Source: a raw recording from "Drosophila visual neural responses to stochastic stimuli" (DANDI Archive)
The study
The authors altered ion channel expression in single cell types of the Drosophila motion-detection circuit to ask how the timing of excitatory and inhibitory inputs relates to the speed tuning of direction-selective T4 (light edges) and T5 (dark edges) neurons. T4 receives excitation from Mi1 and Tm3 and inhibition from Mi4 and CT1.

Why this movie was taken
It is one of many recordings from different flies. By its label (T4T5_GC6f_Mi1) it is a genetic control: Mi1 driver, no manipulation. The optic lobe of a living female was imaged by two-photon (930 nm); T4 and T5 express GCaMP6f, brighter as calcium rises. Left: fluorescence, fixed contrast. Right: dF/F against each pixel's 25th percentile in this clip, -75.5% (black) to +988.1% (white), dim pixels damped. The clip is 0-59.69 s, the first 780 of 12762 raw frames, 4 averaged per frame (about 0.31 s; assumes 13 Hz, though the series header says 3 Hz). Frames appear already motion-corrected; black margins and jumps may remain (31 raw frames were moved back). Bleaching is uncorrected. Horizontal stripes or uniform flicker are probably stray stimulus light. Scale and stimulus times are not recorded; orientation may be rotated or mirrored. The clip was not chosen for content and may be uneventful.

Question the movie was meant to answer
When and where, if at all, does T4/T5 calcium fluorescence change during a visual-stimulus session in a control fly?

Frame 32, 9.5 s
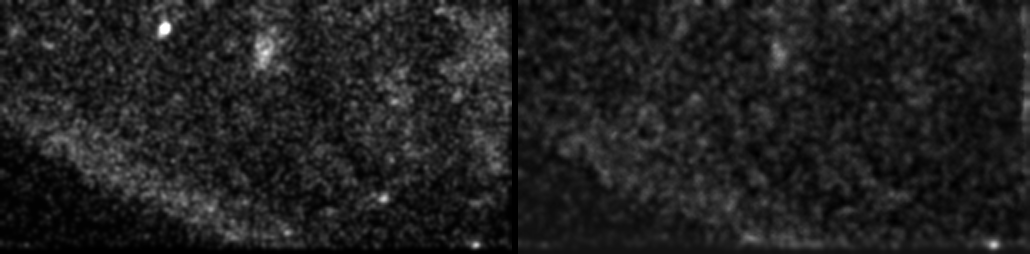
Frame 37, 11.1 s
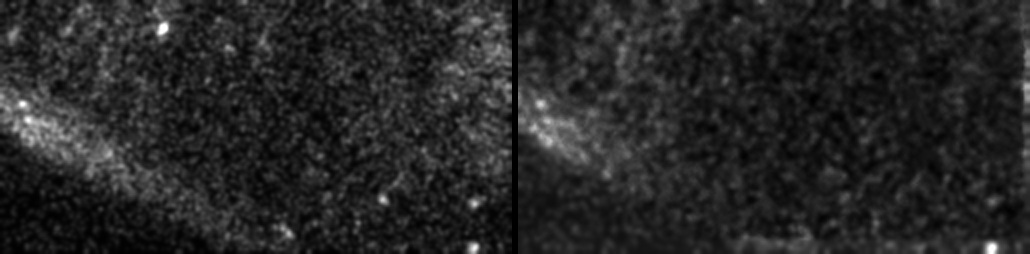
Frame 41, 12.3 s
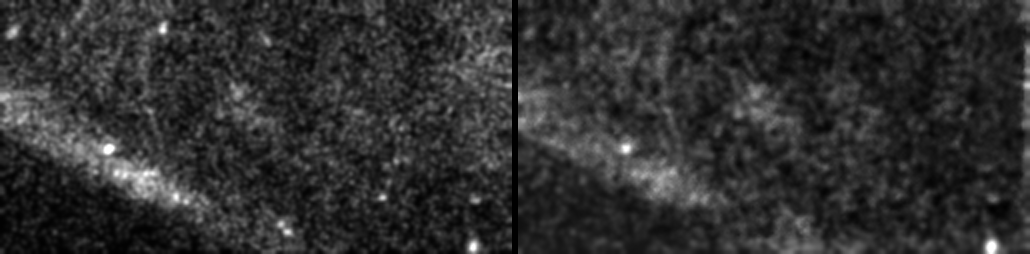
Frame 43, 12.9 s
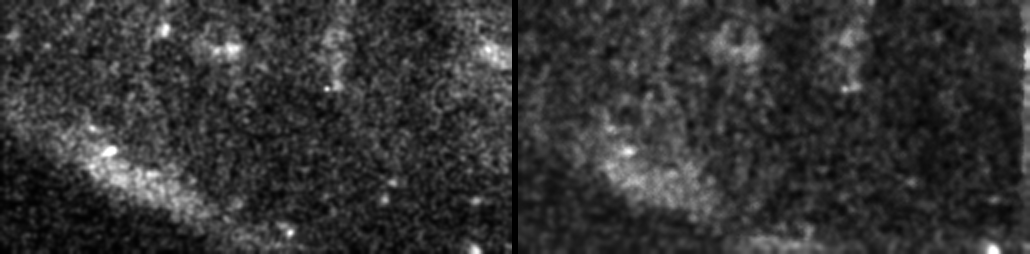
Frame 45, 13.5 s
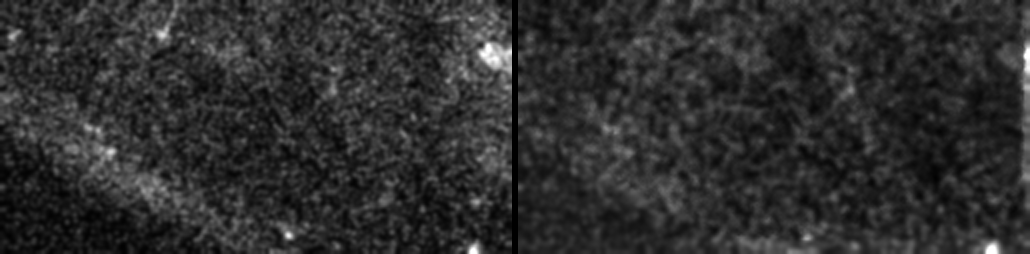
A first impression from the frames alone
One small deep site leads the sweep of deeper activity in some episodes and follows it in others. A compact cluster at about the same tissue place brightens before the deeper patches in three episodes: 9.5 s (patch at 11.7 s), 22.2 s (patches at 24.0 s) and 57.8 s (patch at 59.7 s), each lead being roughly 2 s. When the deep sweep reverses, the same region brightens after it: upper-margin activity at about 37-38 s follows the 33.5-35.1 s sweep, and a cluster at 47.7-48.3 s follows the 45.2-47.1 s sweep. The notes treat several of these separately, partly as an arbor returning to focus. The flipped order across rising and falling light looks like a site whose receptive field lies to one side of the swept columns, served by both T4 and T5 or by overlapping layers. That interpretation is inference. Standing structure there, a dot already visible at 45.8 s and the arbor at 34.5-42.5 s all confuse the timing.

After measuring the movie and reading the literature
Small motion-cell patch leads, then follows, neighbours
In one moving fly brain a small patch lit up before deeper spots in two visual sweeps and after most of them in one, probably because edges crossed a map of visual space in opposite directions, a reversal seen clearly in two of five other flies but not tested directly in this one.

The test that would settle this, the same deep sites followed through many sweeps of known direction, cannot be run: the clip has five sweeps and no stimulus record, and only 1 of 9 fixed deep sites responds in both a leading and a lagging sweep. The claim is therefore small.

T4 and T5 cells tile visual space, so an edge should light them in sequence, and an edge moving back in reverse. One compact patch brightens in 3 of 5 sweeps, at 9.5, 48.0 and 57.8 s, in the same place. It leads deeper sites in two and follows most, not all, in one. Two of the first reader's five events are something else: a dot about 15 display pixels away, brightening at 22.2 and 37.5 s, which also precedes the 46.5 s sweep. A bright arbor covers the region from 34.5 to 42 s with no sweep.

The brain moves a lot. Frames matched for offset and reference puncta are dimmer on average, and none reaches an event's peak, but some overlap the weaker event frames, and axial position was not measured. Averaging over 0.31 s cannot produce lags of 1.5-2.5 s, but this one-minute excerpt limits the count.

Other flies suggest the cause. In two of five, activation order is kept across light 1, dark 1 and light 3, kept between light 2 and dark 2, and reversed between these groups wherever it could be tested. This fits edge direction and not brightening against darkening, so the first reader's flip across rising and falling light is not supported, while a receptive field to one side is. Two more flies agree for light against dark comparisons but are mixed or contrary among light sweeps, and one cannot be tested.

The main movie does not supply the same proof. Its only well-sampled opposite comparison keeps its order (67 sites, concordance 0.88); a second site at (400,102) leads the patch in both light 1 and dark 2; the patch is silent in dark 1 and 2 s early at 34.8 s. Direction-alternating edges over a retinotopic map remain likeliest, at about 60%. Whether T4 and T5 both serve the patch is untested.

The source paper could not be opened. The nearest paper opened, PMC13211874, starts sessions with moving ON and OFF edges and uses response timing to separate terminals. Nothing beyond one more example of ordinary retinotopy is left as new, plus a caution about pooling neighbouring processes in a moving brain.

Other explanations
1. Focus change, or motion-correction and averaging artefact (about 15%). For: margins shift by up to 14 native px and the three P events have similar offsets; axial position is unmeasured. With offset and reference puncta matched together, quiet values average 52, 86 and 103 for the three events, but single frames reach 148, 212 and 212, overlapping weaker event frames (153, 173, 203) though not the peaks (220, 266, 279). Against: motion predicts the cluster with r -0.08, but fixed puncta with 0.39-0.63. Averaging 4 raw frames (0.31 s) cannot make lags of 1.5-2.5 s.
2. Spontaneous or non-sweep activity falling in the sweeps by chance (about 15%). For: the arbor and dot are active at 16-25 and 34.5-42 s without a sweep; only three P events. Against: P repeats in light 1 and 3 within one frame of the expected interval.
3. Different partner sites or layers, with edges along another axis, giving apparent flips without a one-dimensional map (about 10%). For: only one shared deep partner; (400,102) does not flip.
4. Polarity sets the order: not supported. In the two clean flies order follows the schedule class and not light or dark.
5. Several processes pooled as one site: shown for 2 of the 5 cited events, and for the arbor; possible inside P too.

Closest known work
PMC13211874 (opened), nearest: T4/T5 sessions begin with ON and OFF edges in four directions, and pixels are clustered into axon terminals by position and timing of the preferred-direction response. Same: sites differ in when an edge arrives. Differs: timing is an ROI tool, and order reversal is not described in the passages read. Left as new: only this one example.
PMC10522332 (opened): T4/T5 ROIs classed by light against dark edges; no site order in the passages read.
PMC5582866 (opened): retinotopic columns and strong direction selectivity for ON and OFF edges; no site-order analysis in the passages read.
PMC5047565 (opened): terminal maps for motion directions with gratings; no lead or lag in the passages read.
PMC6917495, PMC4978522: seen in a search, not opened.

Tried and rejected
Cluster as a single ROI (rejected). The 22.2 and 37-38 s events as the same patch (rejected). Motion offset as sole cause of the cluster (not supported). Tissue-wide reversal in the main movie (not found). Latency order in rec_15982548 (too few sites). Eight literature searches found no explicit report of order reversal; the last two added nothing. The full 12762-frame recording was not available. Corrections to the earlier draft: concordances are now stated for every pair; probability lowered from 80% to 60%; literature count corrected from eleven to eight; the z values of the separate dot and single-frame overlaps are now reported.

